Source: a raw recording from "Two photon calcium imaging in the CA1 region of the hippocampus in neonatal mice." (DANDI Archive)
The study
The authors image hippocampal area CA1 with a two-photon microscope in unanaesthetised, head-fixed mouse pups 5 to 12 days old, usually while recording spontaneous movements. They ask how the activity of pyramidal cells and inhibitory interneurons relates to the pup's own movements, and whether this changes with age.

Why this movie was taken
It is one of many recordings in that collection, not chosen for what it shows, and may be uneventful. It shows the pyramidal cell layer of a wild-type (SWISS) pup at postnatal day 9, with no stimulus. GCaMP6s (grey, brighter when calcium rises) was delivered by AAV with a Syn promoter, injected into the ventricle at birth, and is expressed in both pyramidal cells and interneurons; no marker separates them here. One panel, 1 µm per pixel as shown (nominal), about 366 by 364 µm. The excerpt is raw frames 3492-3998 of 12500, acquired at about 8.5 Hz, 3 averaged per frame (about 0.35 s each), covering 0 to 59.43 s. Long movements were logged at 0.0, 7.8-12.4, 19.3-22.2 and 46.7-59.4 s. The authors corrected motion, but body movements can still shift the focal plane. Averaging blurs fast events; light smoothing, fixed contrast, trimmed edges; no bleaching correction stated.

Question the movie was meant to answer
Which cells change in brightness, when, and does this have any relation to the pup's movements?

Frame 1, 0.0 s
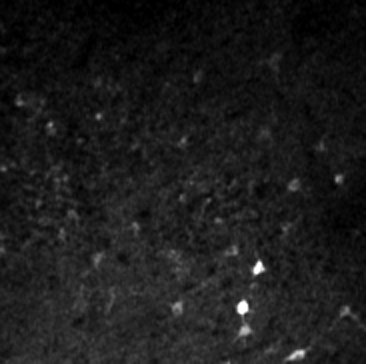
CA1 at postnatal day 9 is a circuit still being assembled. Densely packed pyramidal cells send excitatory output, and scattered GABAergic interneurons of varied shape control when they fire. Spikes open voltage-gated calcium channels, and GCaMP6s converts the calcium entry into brightness that takes a second or more to decay, so this signal follows bursts and population events better than single spikes. In newborn rodents, other work shows that twitches and limb movements send sensory feedback that can recruit hippocampal activity, while maturing inhibition increasingly restrains it. The recording asks whether these cells follow the pup's own movements.

At this moment most of the layer is quiet: pyramidal somata merge into a dim, grainy mesh, with only faint individual cell bodies. A few cells stand out strongly, including a triangular soma, a rounded one with a dimmer, process-bearing neighbour, and an elongated one near the same edge of the field. Their isolation and visible processes suggest interneurons, but shape alone cannot settle it. They may be active, or may simply hold more indicator or have higher resting calcium; one frame cannot tell. A movement is logged at 0.0 s, so this may not be a resting baseline.

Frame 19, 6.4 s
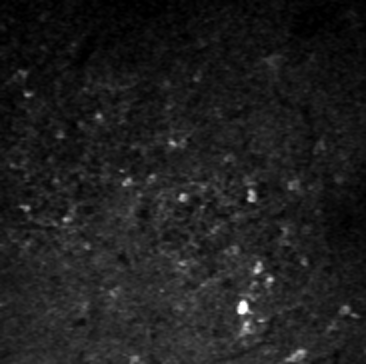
The network goes from a fading calcium signal to a scattered, near-synchronous recruitment of cells. Over the first 4 s the triangular soma loses much of its brightness and the elongated cell dims too, so part of their initial glow was probably elevated calcium being cleared after firing around the movement logged at 0.0 s. The rounded cell dims less and brightens again by 6.4 s; high indicator content or sustained activity could both explain its persistence.

Single cells light up briefly from about 3 s, then by 6.4 s many small somata, most clearly in the middle of the layer, brighten within about a second while most neighbours stay dim. The diffuse signal between somata, probably neuropil (dendrites and axons) plus out-of-focus cells, also climbs, to about a quarter above its quiet level. This suggests shared excitatory drive that reaches much of the tissue but brings few somata to strong firing. It precedes the next logged long movement (7.8 s) by over a second, so that movement's feedback cannot have caused it, though an unlisted twitch could. Brighter cells stay in place, but a slight focal shift may contribute.

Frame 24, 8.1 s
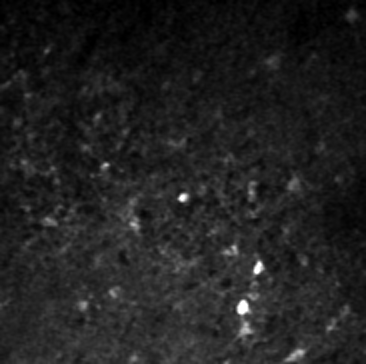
The population event breaks up into a staggered sequence, with some cells clearing calcium while others are still being recruited. Many somata that lit at 6.4 s dim within about a second. The upright pair right of centre peaks near 6.7 s and has largely faded by 7.8 s, as expected after a brief burst. Meanwhile, two cells left of centre brighten abruptly at about 7.1 s, then weaken. The compact central soma and the cell just above the persistent rounded one keep rising and stay bright, suggesting repeated firing rather than slow decay alone.

Behind these cells, the diffuse neuropil and out-of-focus signal climbs to more than a third above its quiet level by 7.4 s, dips briefly at 7.8 s, then rises again. A barrage of input spread over a second or more, perhaps passed on through local connections, fits this better than a single volley. Most of it precedes the movement logged at 7.8 s, so feedback from that movement cannot have started it; preparatory drive or unlogged twitches could. The renewed rise at 8.1 s coincides with movement onset, but fine texture also changes, so slight focal shift is possible.

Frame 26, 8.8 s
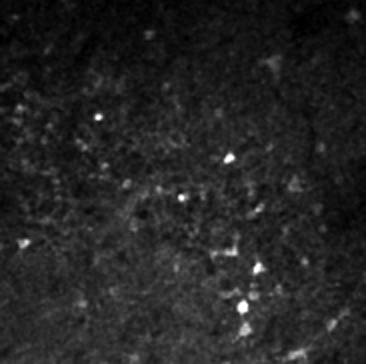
As the logged movement continues, separated cells brighten on top of a tissue-wide rise in the diffuse signal, although real calcium entry is now mixed with a change in which tissue is in focus. The best candidates for new firing are two compact somata, one above and to the right of the persistent central cell and one in the upper left of the layer. Both were faint at 8.1 s, bright by 8.5 s and brighter still at 8.8 s, a steady rise that fits GCaMP6s reporting a burst. They light in the same frame, so they may share input, possibly sensory feedback.

Other cells change outline as well as brightness: the central soma looks smaller and rounder, an angular, process-like structure lengthens below and to its right, and a branched cell appears near the left edge. Calcium would not reshape cells, so the plane has probably shifted, and some cells may only be entering or leaving focus. Few somata are strongly lit, but the signal between them reaches nearly 60% above its quiet level. That rise began before the movement and spans the field, so it probably reports broad neuropil calcium that the movement may be boosting.

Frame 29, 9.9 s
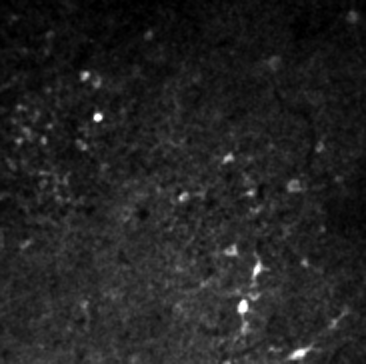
CA1 reaches the peak of a broad activation about a second after movement onset, while moving tissue makes single cells harder to read. The diffuse signal between somata is nearly 60% above its quiet level at 8.8-9.2 s and starts to fall by 9.9 s, and a cluster of small somata lights near the left edge, in the upper part of the layer. More cells are bright than before the movement. The rise began earlier, so feedback may amplify this event rather than start it.

Depth changes too. The cell above the persistent rounded one shows longer processes, that cell's lower neighbour thins from a soma to a strand, and a cell at the right becomes a ring, as expected where the plane crosses a GCaMP-poor nucleus. The elongated cell brightens as its processes sharpen, so its earlier fading may also have been partly focal.

The upper-left soma keeps its place and brightness, the best case for sustained calcium after a burst. Its counterpart right of centre stays bright until 9.6 s, then loses about 40% within one frame, faster than GCaMP6s usually decays, so focus probably contributes. Two neighbours above the upper-left soma become clear at 9.6 s and persist.

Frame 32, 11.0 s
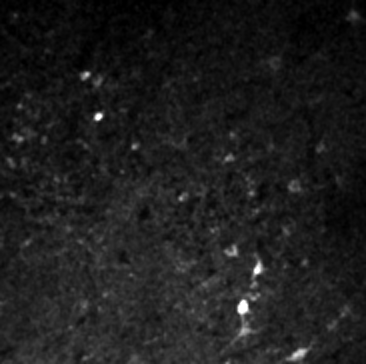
Three seconds into the movement, the layer is mostly clearing calcium, with little sign of new recruitment. The diffuse neuropil signal falls from nearly 50% to about 20% above its quiet level. The central soma and the small one to its right dim stepwise over about a second, a pace that fits GCaMP6s decay after a burst. The cluster near the left edge also fades, but its fine pattern changes too, so focus probably contributes there.

One small soma below and to the right of the bright upper-left cell goes against this trend: barely visible at 9.9 s, it brightens by 10.6 s and is still clear at 11.0 s while staying in place, the best candidate for new firing. The upper-left soma has now stayed bright for over 2 s, suggesting repeated spikes, though slow indicator decay could account for part of it.

Depth is still shifting: below the persistent rounded cell, its neighbour regains a triangular body and branching processes while the elongated cell's processes fade. The broad activation is thus subsiding although the movement continues, so movement alone does not sustain it.

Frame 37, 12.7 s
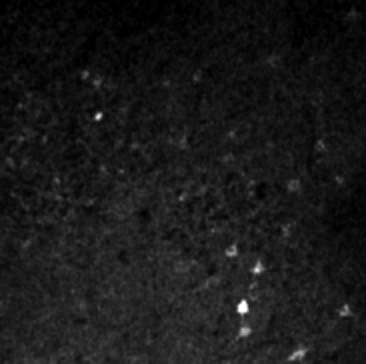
As the logged movement ends at 12.4 s, the layer keeps clearing calcium and no new population event appears. The bright upper-left soma stays in place but dims progressively, and the two neighbours above it fade too. These gradual declines fit GCaMP6s reporting the end of firing. The small soma I proposed as newly active at 11.0 s fades almost to background by 11.7 s. That could be a brief burst, but so quick a loss leaves a focal change equally plausible.

Near the elongated cell, a triangular soma emerges from faint strands by 12.0 s and sharpens through 12.7 s. Meanwhile the persistent rounded cell's lower neighbour loses its branches and becomes compact, and the cell above it shortens. These changes of outline suggest the tissue is settling at another depth, so the triangular soma's appearance is weak evidence for firing. The rounded cell stays bright throughout, with no visible link to the movement's end.

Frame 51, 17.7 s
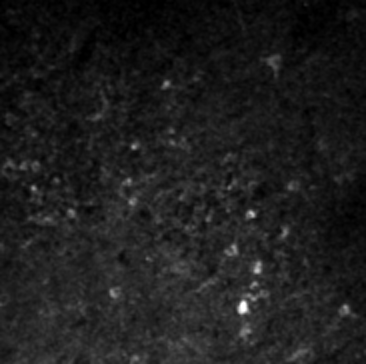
In the pause between logged movements, CA1 passes from isolated, one-at-a-time activations to a sparse group recruitment. A small soma beside the persistent rounded cell is bright at 13.4 s and dims over the next two seconds. One in the upper layer then lights at 14.9 s, and an adjoining pair left of centre at 15.9 s, each fading over about 1-2 s. Compact somata that brighten in place and fade at this pace fit brief bursts reported by GCaMP6s, here without a logged movement.

By 17.7 s several scattered cells brighten together, including a compact soma right of centre and others in the upper and left layer, while the diffuse neuropil signal climbs by about a quarter from its level near 15.5 s. As at 6.4 s, this comes over a second before the next logged movement (19.3 s), so its feedback cannot be the cause. Two cases could be coincidence, preparatory drive or unlogged twitches.

Focus still shifts: a curved strand replaces the faded upper-left soma, and the elongated cell dims, so the branched cell sharpening at upper right by 17.0 s is weak evidence for firing.

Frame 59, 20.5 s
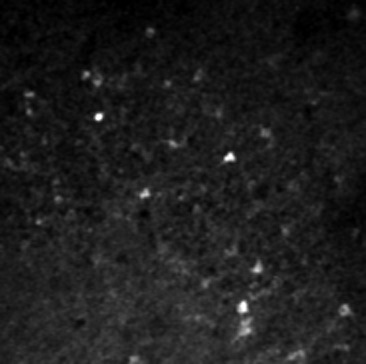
Sparse firing before movement gives way to a different set of bright cells about a second into the new movement, logged from 19.3 s. The soma right of centre fades over about 1.5 s, as expected of GCaMP6s after a burst. Cells beside the persistent rounded one brighten by 18.0 s and an upper-layer cell with a thin process by 18.7 s, then both weaken, so the 17.7 s recruitment was staggered and the layer is fairly dim at movement onset.

Between 19.5 and 20.2 s, three separated somata become bright: one in the upper left, one above the centre and one left of centre. The first two are apparently the pair that lit together after the 7.8 s onset, and they again rise in the same frame (19.8 s), hinting at repeated, shared drive from movement feedback. This time the diffuse neuropil signal barely rises, so broad activation does not follow.

However, the rounded cell's lower neighbour also regains its branches, while the upper-right branched cell disappears. The plane has shifted with the movement, so repetition alone does not prove firing.

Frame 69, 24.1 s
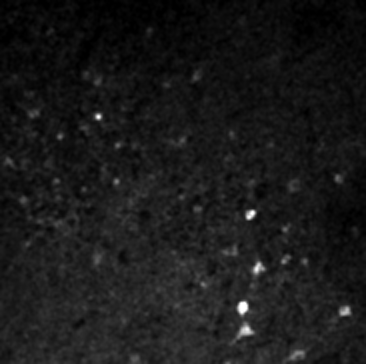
As the movement ends at 22.2 s, the cells that lit after its onset clear calcium, and one other cell then fires strongly in the pause. The soma left of centre fades over about a second and the one above centre over nearly two, a pace that fits GCaMP6s decay after a burst. The upper-left soma stays bright until 23.3 s before dimming, so it probably kept firing.

A compact soma above the persistent rounded cell's upper neighbour, apparently the one right of centre that fired at 17.7 s, is invisible at 22.3 s, bright by 22.6 s, brighter at 23.0 s and weaker by 24.1 s. Nearby cells hold their outlines across that rise, making this one of the clearest bursts so far. It begins after movement stops, so it could be delayed feedback, release from inhibition or spontaneous firing; its earlier burst without movement makes spontaneous firing plausible. By 24.1 s a few small, scattered somata also brighten faintly.

The rounded cell's lower neighbour regains a compact triangular body by 22.3 s, so its brightening during movement is probably partly focal.

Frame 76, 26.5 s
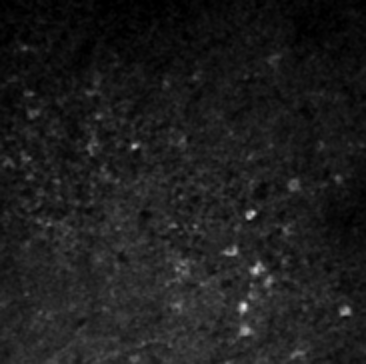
With no long movement logged, CA1 clears calcium from earlier bursts while single cells fire at different times. The compact soma that fired at 23.0 s dims gradually without changing outline, and the upper-left one fades to near background by 26.5 s. That supports real bursts reported by slowly decaying GCaMP6s.

Between 24.8 and 25.5 s, two other cells brighten: a small soma below and to the right of the fading upper-left one, and a cell touching the persistent rounded cell's upper neighbour. The first stays bright for about a second; the second fades over a similar time. Both could be spontaneous bursts or responses to unlogged twitches.

Focus probably shifts too: a beaded neurite, perhaps a dendrite or axon, appears beside the rounded cell and then fades, while speckled, process-like patches emerge to its left by 26.5 s. The rounded cell itself dims and shrinks, and its lower neighbour loses its process, so their dimming need not mean reduced firing.

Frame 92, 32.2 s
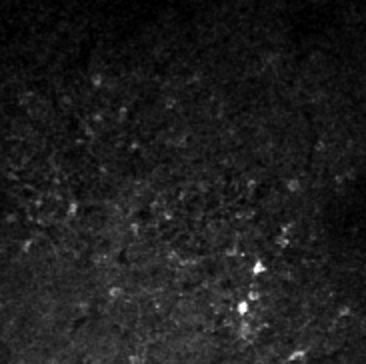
With no long movement logged, individual CA1 cells keep bursting in a staggered order, sometimes next to each other, so local activity continues without detectable gross movement. The soma right of centre that is bright at 26.5 s fades by 29.4 s, while one left of centre lights abruptly at 27.2 s and a cell touching it by 27.9-28.3 s. Both then decay over one to three seconds; the first keeps fading through 30.4 s although its outline alters slightly, so there is no sign of a second burst. This sequence could reflect shared input or local connections, but one pair cannot show that.

Higher in the layer, one soma shines at 27.6 s and fades. A different soma, about 30 µm away, rises from 29.4 s and peaks at 30.4 s, when a cell to its lower right also lights, fitting brief bursts in separate cells rather than repeats in one.

Near the persistent rounded cell, depth still drifts: a ring-like soma sharpens while the lower neighbour blurs. The rounded cell regains size and brightness, so its earlier dimming was probably partly focal.

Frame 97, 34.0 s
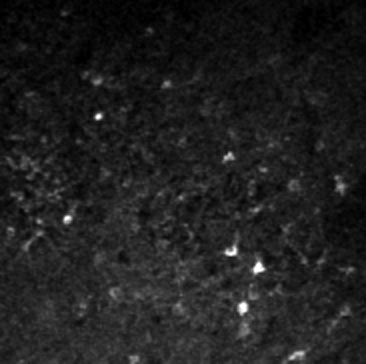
CA1 breaks a second of near-quiet with another sparse, staggered recruitment of separated cells. At 33.3 s a compact upper-left soma and one above the centre-right of the layer light abruptly; the second is already dimming by 34.0 s. These are apparently the same two somata that lit together after the movement onsets at 7.8 and 19.3 s, now active without a logged movement. At 33.6 s a soma on the left brightens, as does the crescent-shaped cell beside the triangular soma. This crescent cell is a strong case for real calcium entry: it holds the same faint outline for over a second, then brightens in two steps, its upright process with it. The diffuse neuropil signal also rises modestly.

The next long movement is over 12 s away, so this event weakens the idea that such recruitments prepare long movements. The triangular soma smears briefly at 33.3 s, suggesting tissue motion, so an unlogged twitch and its sensory feedback are plausible. The surrounding cells mostly keep their pattern, so the two somata probably did fire. Thin branches that appear at left and right by 33.6 s, and the right-edge cell's second lobe, are weaker evidence.

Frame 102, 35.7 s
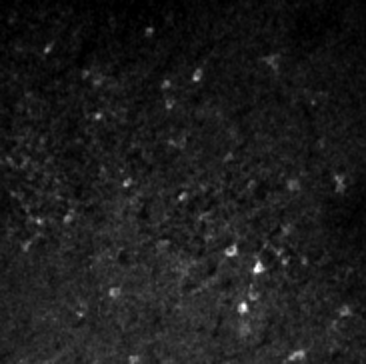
CA1 clears calcium from the 33.3-34.0 s recruitment while other cells become active one after another, so the event spreads over about two seconds rather than ending as a single volley. The upper-left soma, the left soma and the one above the centre-right all dim stepwise in place, a pace that fits GCaMP6s decay after brief bursts. The crescent cell dims too, and its upright process fades by 35.0 s while its soma closes into a ring around a darker centre, probably the GCaMP-poor nucleus.

Meanwhile a compact central soma brightens from 34.3 s and one left of centre from 35.0 s; both hold their position and stay visible, making them the better candidates for new firing. An upper-layer soma also brightens with a thin process, probably a dendrite, which then fades.

The branched upper-right cell re-emerges and strands appear beside the triangular soma as others vanish, so a depth shift probably contributes. No long movement is logged, leaving delayed twitch feedback or spontaneous local activity possible.

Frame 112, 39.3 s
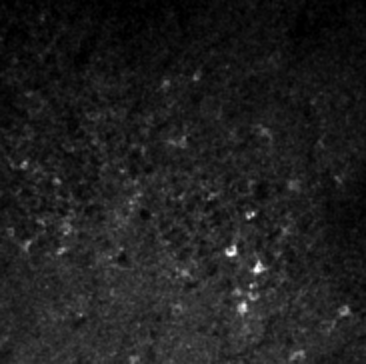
The central and left-of-centre somata clear calcium within about two seconds, and activity passes to two larger, process-bearing cells. A multipolar cell, below and to the left of the crescent cell, is only faint haze at 36.8 s. By 37.5 s its soma and several dendrite-like processes shine, then fade over about two seconds, processes first. The abrupt rise and slow decay fit a burst carrying calcium into the dendrites. Its shape suggests an interneuron, but is not proof. The crescent cell brightens from 36.4 s and stays bright to 38.6 s, as expected of repeated firing. Shared input could recruit both.

Focus may contribute: the triangular soma dims and then recovers, while branched upper cells sharpen briefly by 38.2-38.6 s.

At 38.9 s a tight pair above the crescent cell lights, at the place of the soma that fired at 22.6 s. By 39.3 s small scattered somata on the left join and the diffuse neuropil signal has jumped by nearly a third, so another recruitment is beginning. The next long movement is over 7 s away, so spontaneous input or an unlogged twitch is likelier than movement feedback.

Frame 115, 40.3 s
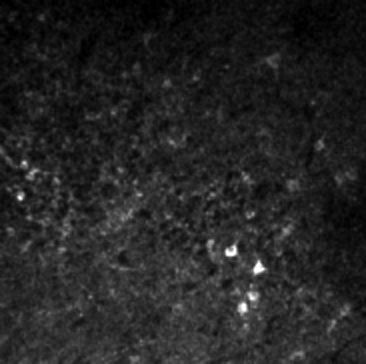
The recruitment that began at about 39 s grows into a broad activation of the layer without a logged movement. The diffuse signal between somata climbs from about 30% to nearly 60% above its quiet level within a second, probably as calcium rises in dendrites and axons across the tissue, and the grain of small somata stands out more clearly. Against this rise, single cells follow a staggered order. The tight pair above the crescent cell dims over about a second, as do the lower somata on the left, and the multipolar cell sinks into background. Meanwhile, two compact somata near the left edge brighten by 39.6 s. The lower one keeps brightening and a neighbour of the upper one lights by 40.3 s, so nearby cells probably share input.

The ring-like cell above the persistent rounded one brightens progressively while its ring shape persists, making calcium entry plausible. The crescent cell stays bright, consistent with continued firing.

Depth also drifts: the branched upper-right cell gradually re-emerges and the triangular soma fills out, so the faint elongated profile beside the crescent cell at 40.3 s is ambiguous. Local activity or an unlogged twitch could start this event.

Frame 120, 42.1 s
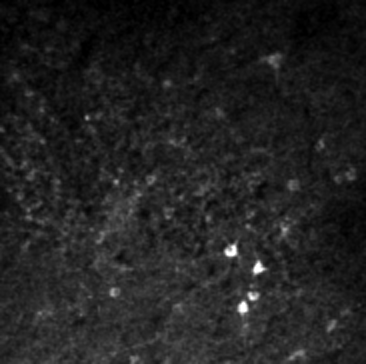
The broad activation that began at about 39 s peaks and then starts to run down. The diffuse neuropil signal is greatest at 40.7-41.0 s, about two thirds above its quiet level, the strongest yet and slightly above the peak after the 7.8 s movement onset. The number of lit somata peaks with it. So CA1 can reach this level with no logged long movement, though an unlogged twitch could have contributed.

The left-edge somata then dim stepwise to near background by 42.1 s, a pace that fits GCaMP6s decay after brief bursts. The crescent cell brightens once more at 40.7 s, filling in its dark centre and lighting its upright process, then reopens into a ring by 42.1 s. This fits another burst on top of sustained firing, since its outline holds. A small two-lobed soma left of the crescent cell, near the layer's centre, lights by 41.0 s and fades within a second, a clear new recruit.

A ring-like soma in the lower left emerges gradually from 40.7 s and persists, while the branched upper-right cell and right-edge pair sharpen, so slow focal drift probably explains these. The elongated profile beside the crescent cell fades by 41.7 s and remains ambiguous.

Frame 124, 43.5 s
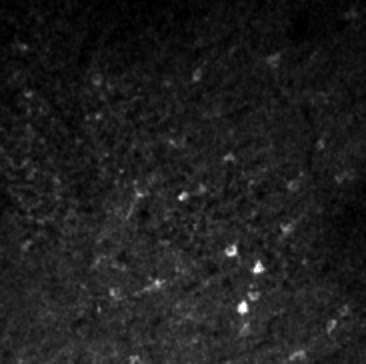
While the broad activation of 39-42 s clears, CA1 starts another sparse recruitment, and the crescent cell's activity winds down. A compact central soma brightens from 42.5 s and is still bright at 43.5 s, while its outline barely changes, so it is the best case for calcium entry from a burst. A soma above and to its right lights at the same time but fades within about a second. It is apparently the one that lit after the 7.8 and 19.3 s onsets and at 33.3 s. The whole image softens for one frame at 42.5 s, suggesting brief tissue motion, so feedback from an unlogged twitch could have driven both.

At 42.8 s a bright spot with a beaded process appears between the lower-left ring-like soma and the crescent cell, then weakens. This could be calcium in a dendrite, perhaps of the multipolar cell active at 37.5 s in the same region, or a neurite entering the plane. Focus does seem to drift: a small cell left of centre gains a thin process, and the branched upper-right cell loses its process. The crescent cell's dimming fits calcium clearance but may be partly focal. The next long movement is over 3 s away, so its feedback cannot be the cause.

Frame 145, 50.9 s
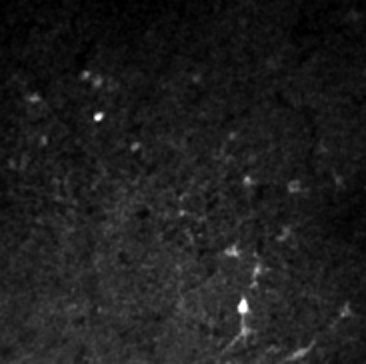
CA1 moves from local bursts before the movement to a sparse pattern that recurs during it. A flat, two-lobed soma near the layer's centre, about 30 µm from the one that lit at 41.0 s and so a different cell, flares at 44.6 s and is less than half as bright by 46.0 s. From 44.9 s the crescent cell fills its dark centre and lights its upright process, fitting renewed calcium entry. A branched cell left of centre is brightest at 45.3-45.6 s. All this precedes the movement logged from 46.7 s, so its feedback cannot be the cause.

At 47.4 s the upper-left soma and the one above the centre light together, as they did after the onsets at 7.8 and 19.3 s and at 33.3 s. The upper-left soma stays bright through 50.9 s, when two neighbours above it brighten too. This third onset strengthens the case for feedback-driven firing, although the same pair also fired without logged movement. The rounded cell's lower neighbour again regains its branches and the elongated cell sharpens, so focus still contributes. The crescent cell becomes triangular, making its later dimming ambiguous. Broad recruitment is still absent four seconds in.

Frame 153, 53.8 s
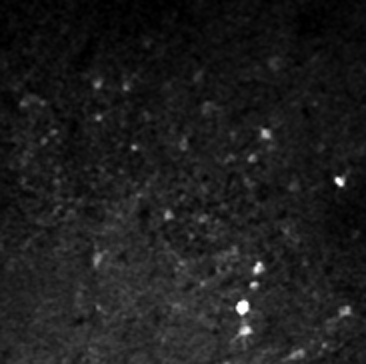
Five to seven seconds into the movement, CA1 activity passes from the upper-left soma to other separated cells. That soma dims between 51.3 and 52.0 s and stays dim while the rounded cell's lower neighbour keeps its branches. The plane is therefore roughly stable, so the soma's brightness was not simply due to the plane returning, as I suggested might be the case. It probably did fire, but its drive did not last as long as the movement.

A compact soma touching the rounded cell's upper neighbour brightens abruptly at 52.0 s, then fades by 53.4 s while nearby outlines hold, one of the clearest bursts during movement. A soma left of centre peaks at 52.4-52.7 s, and a process-bearing right-edge cell lights at 52.4 s and stays bright, suggesting repeated firing. Sensory feedback could drive this staggered sequence, but similar ones occurred without logged movement.

By 53.8 s the crescent and ring-like cells fade and the lower neighbour becomes compact. Depth has shifted, so the two somata newly visible right of centre are ambiguous.

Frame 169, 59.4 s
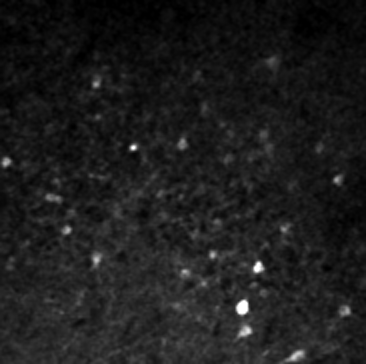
Late in the long movement, CA1 falls to a low level of single-cell firing, then recruits another sparse group about 12 s after movement onset. The right-edge cell stays bright until about 56.2 s, then dims in place, fitting GCaMP6s clearing calcium after sustained firing. A compact soma just above and to the right of the persistent rounded cell appears by 56.6 s and fades by 58.4 s while neighbouring outlines hold, a good case for a burst.

A soma left of the rounded cell's upper neighbour peaks at 58.4 s. By 59.4 s the small soma below and to the right of the now dim upper-left soma shines strongly, and several separated cells on the left brighten. Sensory feedback could drive them, but similar groups fired without logged movement. The elongated cell sharpens and the branched upper-right cell re-emerges, so focus contributes.

Across the excerpt, strong somatic firing stays sparse and staggered, but the diffuse neuropil signal shows two broad activations: one that began before the 7.8 s onset and grew after it, and a slightly larger one at 39-43 s without logged movement. The later onsets had no comparable rise. The upper-left soma and the one above the centre lit together after all three onsets, but also at 33.3 s, so coupling to movement is suggestive, not exclusive.

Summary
In CA1 at postnatal day 9, excitatory input and developing inhibition determine which cells fire, and GCaMP6s reports the resulting calcium for a second or more. Strong somatic firing stayed sparse: small, changing sets of cells became active over one to two seconds, then cleared calcium. Behind them, the diffuse signal between somata, probably neuropil plus out-of-focus cells, rose across the field in two broad activations. One began near 6 s, before the 7.8 s movement onset, and peaked at 8.8-9.2 s, after it. The other, slightly larger, ran from 39 to 43 s with no logged movement. Smaller rises came near 18, 27 and 34 s. An upper-left soma and one above the centre lit together after the onsets at 7.8, 19.3 and 46.7 s, and also at 33.3 s. Clear single-cell bursts came at 22.6 s, between movements, and 52.0 s, during one. A crescent-shaped cell fired repeatedly from 33.6 to about 48 s, and a multipolar cell flared once at 37.5 s. The persistent rounded cell probably combines high indicator content with focal change. Sparse strong firing suggests selective drive, probably limited by inhibition, which this recording cannot measure.

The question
The movie answers this partly. It shows which cells change and when: scattered somata brighten in place and fade over seconds, as at 10.6, 25.5 and 40.3 s. Two separated somata are the best case for coupling to movement: they lit within a second or so of all three onsets. The upper-left one's dimming at 51.3-52.0 s in a fairly stable plane argues for real firing. But both also fired at 33.3 s, when the surrounding tissue pattern hardly changed and no movement was logged, though a brief smear suggests a twitch. Only the 7.8 s onset was followed by a broad rise, already under way, and the largest rise had no logged movement. So long movements neither reliably trigger broad activity nor are needed for it. The elongated cell and the rounded cell's lower neighbour are clearer during movement (11.0, 51.3, 59.4 s), probably partly because the plane shifts, so their brightness is poor evidence. Unlogged twitches remain possible throughout.

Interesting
1. Neighbouring cells sometimes fired close together: a touching pair at 27.2-28.3 s and left-edge somata at 39.6-40.3 s. They may share input, local synapses, gap junctions or lineage. The two separated somata above, more than 100 µm apart, rose in the same frame four times, so closeness is not required. Confidence is low with so few events. Comparing pairwise correlation with distance across all 12500 frames against shuffled data, then making paired recordings, would test this.

2. The crescent cell and multipolar cell were active together near 37.5 s, the latter with calcium in its processes. They could be interneurons sharing excitatory drive, but the crescent cell fired many times and the multipolar cell once, so the overlap may be chance. Confidence is moderate for calcium entry and low for identity. An interneuron marker with faster imaging would help, as would checking whether nearby somata fall silent when they fire.

3. Broad activations arose without logged long movement; in another recording from this pup the two largest rises also fell outside logged movements. They could be network bursts, which in mouse CA1 peak in the second postnatal week after effective inhibition emerges and recruit pyramidal cells almost at random (PMC9762703), or early sharp waves, which touch can trigger in rats but which also arise without movement (PMC10217913). Twitch feedback is the alternative. Confidence is moderate that broad rises occur, low on cause. Simultaneous field recording, muscle recording for twitches and a calcium-independent second channel to correct for depth would separate these.

